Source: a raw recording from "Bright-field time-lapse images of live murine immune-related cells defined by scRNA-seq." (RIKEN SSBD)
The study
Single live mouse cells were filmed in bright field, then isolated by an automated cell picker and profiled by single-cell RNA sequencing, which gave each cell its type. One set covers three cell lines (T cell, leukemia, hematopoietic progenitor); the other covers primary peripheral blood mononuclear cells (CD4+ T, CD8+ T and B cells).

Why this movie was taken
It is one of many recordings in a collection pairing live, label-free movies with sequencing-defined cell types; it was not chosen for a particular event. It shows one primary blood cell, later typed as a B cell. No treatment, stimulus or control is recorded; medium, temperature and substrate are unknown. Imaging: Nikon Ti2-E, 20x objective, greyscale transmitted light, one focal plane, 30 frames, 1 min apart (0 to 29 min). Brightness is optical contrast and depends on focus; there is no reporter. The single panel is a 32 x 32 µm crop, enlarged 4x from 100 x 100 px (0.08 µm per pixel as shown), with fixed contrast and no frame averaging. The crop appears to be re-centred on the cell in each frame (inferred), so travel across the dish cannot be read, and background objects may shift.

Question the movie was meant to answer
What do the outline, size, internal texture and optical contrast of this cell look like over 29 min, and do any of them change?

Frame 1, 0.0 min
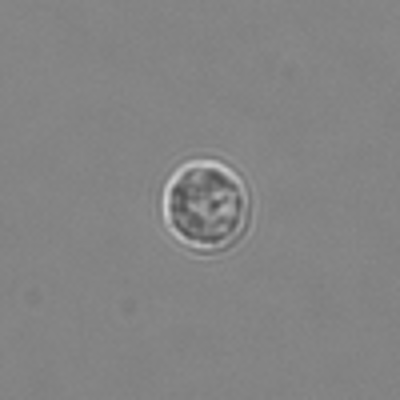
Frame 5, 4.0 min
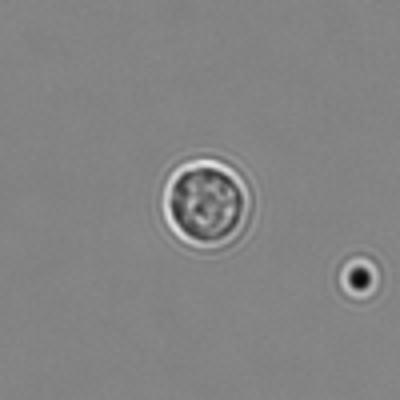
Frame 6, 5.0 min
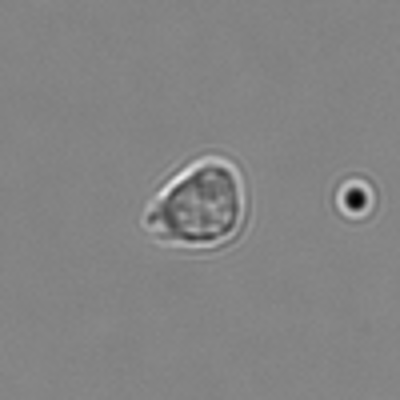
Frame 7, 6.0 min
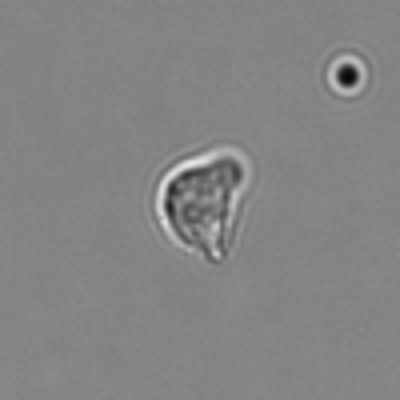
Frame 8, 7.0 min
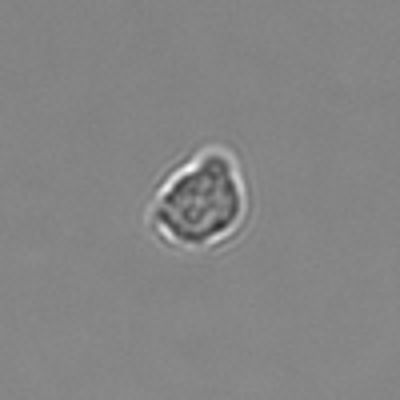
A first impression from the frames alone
Particle pairs keep rigid spacing, so the B cell probably moves past fixed landmarks. Seen: each time two particles are visible together, they shift past the cell while keeping the same separation and orientation. The faint pair at 21-26 min stays about 10 µm apart, within roughly 0.4 µm by eye, for five minutes. The dense and faint pair at 9-10 min also stays rigid across a shift of nearly 10 µm. Known: free micrometre-sized particles in medium would diffuse apart by several micrometres over minutes. Inference: at least the late pair is stuck to the dish or lies on the optics, so the shifts are motion of the cell relative to the dish or field. This weakens the notes' main alternative, medium carrying particles past a stationary cell. It leaves crawling, a loose cell carried over the substrate, or stage drift if the marks are on the optics. The minute-scale stops argue against steady stage drift. If this is crawling, the usual 6-14 µm per minute is brisk for an unstimulated blood B cell.

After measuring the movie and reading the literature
Fixed specks show the B cell really travels
Specks around one mouse B cell stay fixed while the cell travels about 200 micrometres past them in half an hour; because three other tracked cells, one of them always round, travelled in nearly the same direction, passive drift is more likely than crawling, though no flow test was possible.

The crop follows the cell, so at first sight this movie cannot show whether the B cell travels. The specks around it can. All three pairs the reader named keep their spacing: the late pair holds its separation vector to 0.03-0.07 µm over eight frames, and the two early pairs, seen over one interval each, change by under 0.1 µm. Freely diffusing micrometre-sized particles would part by many micrometres in that time (established knowledge).

The blank-looking background is a better ruler. Its faint texture can be matched across 29 of 29 intervals, and 25 speck steps follow it to 0.08-0.15 µm rms. Relative to both, the cell moves about 207 µm in 29 min, at a median of 8.7 µm/min, nearly straight, with a near-stop from 20 to 26 min. It passes beside a dense speck at 10 min without shifting it.

Where do the marks lie? One texture patch recurs in two other movies, so the texture is probably on the camera or optics. The late specks share a small jitter on the whole-pixel grid that the texture does not follow in y; x is ambiguous. I infer that the specks lie on the dish and that the stage returns to nearly the same place. A blank or uncropped field would settle this and is not available.

Why the cell moves is untested. Passive drift of a loosely held cell is my preferred reading, at about 0.7. Of six filmed cells, four move, all within a 30-degree sector of headings (p 0.002 if independent), and one of these is round in all 30 frames. Elongation does not predict speed in the main cell, and the tapered end points along the heading in 7 of 19 steps. Two cells stay put and one moves only near the start and end of its film, so adhesion must vary.

Several measurements go the other way. A neighbour in one movie shares its partner's net heading but not its steps (r -0.45, eight steps, partly in contact), and step sizes in different movies barely correlate, so a uniform flow is not shown. The main cell's velocity is mildly persistent, its long axis is weakly aligned with its heading (p 0.07), and a narrow end trailing would also suit a crawling lymphocyte. Crawling or swimming remains possible.

The record does not mention travel and the paper was not found. Floating suspension lymphoid cells are already in print, as is drift of weakly adhesive lymphocytes. What remains is practical: these re-centred crops hide travel, and their background recovers it.

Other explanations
1. Active crawling or swimming, possibly toward a shared cue. For: polarised changing outline, weak axis-heading alignment, some persistence, uncorrelated neighbour steps; speed within lymphocyte range (crawling 14.2, swimming 6.2 µm/min in CCL21-stimulated human naive T cells). Against: same heading in 4 of 4 moving cells, one of them always round; shape does not predict speed. About 0.25.
2. Marks on optics plus stage drift. For: no blank field; texture is probably on optics; x jitter test ambiguous. Against: specks jitter together, in y independently of the texture; two cells in one field have different step velocities; the cell pauses. About 0.05.
3. Medium carrying the specks past a stationary cell. Against: specks stay with the texture while the cell's crop moves through it; pairs do not diffuse. About 0.01.
4. Crop, enlargement or fixed-contrast artefact. The 4x enlargement was undone by binning; there is no averaging. Against: one dominant correlation peak near whole pixels in 29 of 29 intervals, and the same method gives near zero for 2 still cells. About 0.01.

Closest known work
Nearest: PMC6706139 (opened): Jurkat suspension cells float freely in a dish during imaging unless held by agarose. Same: loose lymphoid cells translate during live imaging. Differs: no dish landmarks, no heading comparison, cell line. What is left as new is only the measurement: recovering travel from a re-centred crop using the background.
PMC10562802 (opened): residual drift washes away weakly adhesive naive lymphocytes; crawling 14.2 and swimming 6.2 µm/min in human naive T cells with CCL21. Differs: T cells, stimulated.
PMC9627044 (opened): wild-type B cells move 7.9 ± 4.7 µm/min in follicles in vivo, so this speed is not unusual for a motile B cell. Differs: tissue, chemokine present.
PMC11355451 (opened): multi-sample microscopy causes stage-relocation jitter that must be separated from cell motion. Same confound; a registration method.
PMC11520405 (not opened; abstract): immune-cell velocities >10 µm/min in label-free movies.

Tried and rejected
Overlap of the main movie's background with the other five: 0 of 5 above chance (z 16-21), so the camera-fixed texture is shown only for plate5_79 with plate1_32, and only inferred for the main movie. 'Plate' may name the sequencing plate rather than the dish. If those two were simultaneous views of one field, the plate5_79 cell should fall inside the plate1_32 crop at frame index 23 (inferred from paths); none is seen.
Splitting fine and coarse texture was inconclusive. Speck tests in other movies lacked specks. Core contrast falls with speed in the main movie (rho -0.50, p 0.006), driven by the pause; elsewhere absent or opposite (plate5_56 rho 0.39, p 0.04); not pursued. In plate1_32 two intervals with correlation below 0.4 were excluded. Speed script failed once on a number type (rerun 14); mosaic match failed on array shapes (rerun 19).

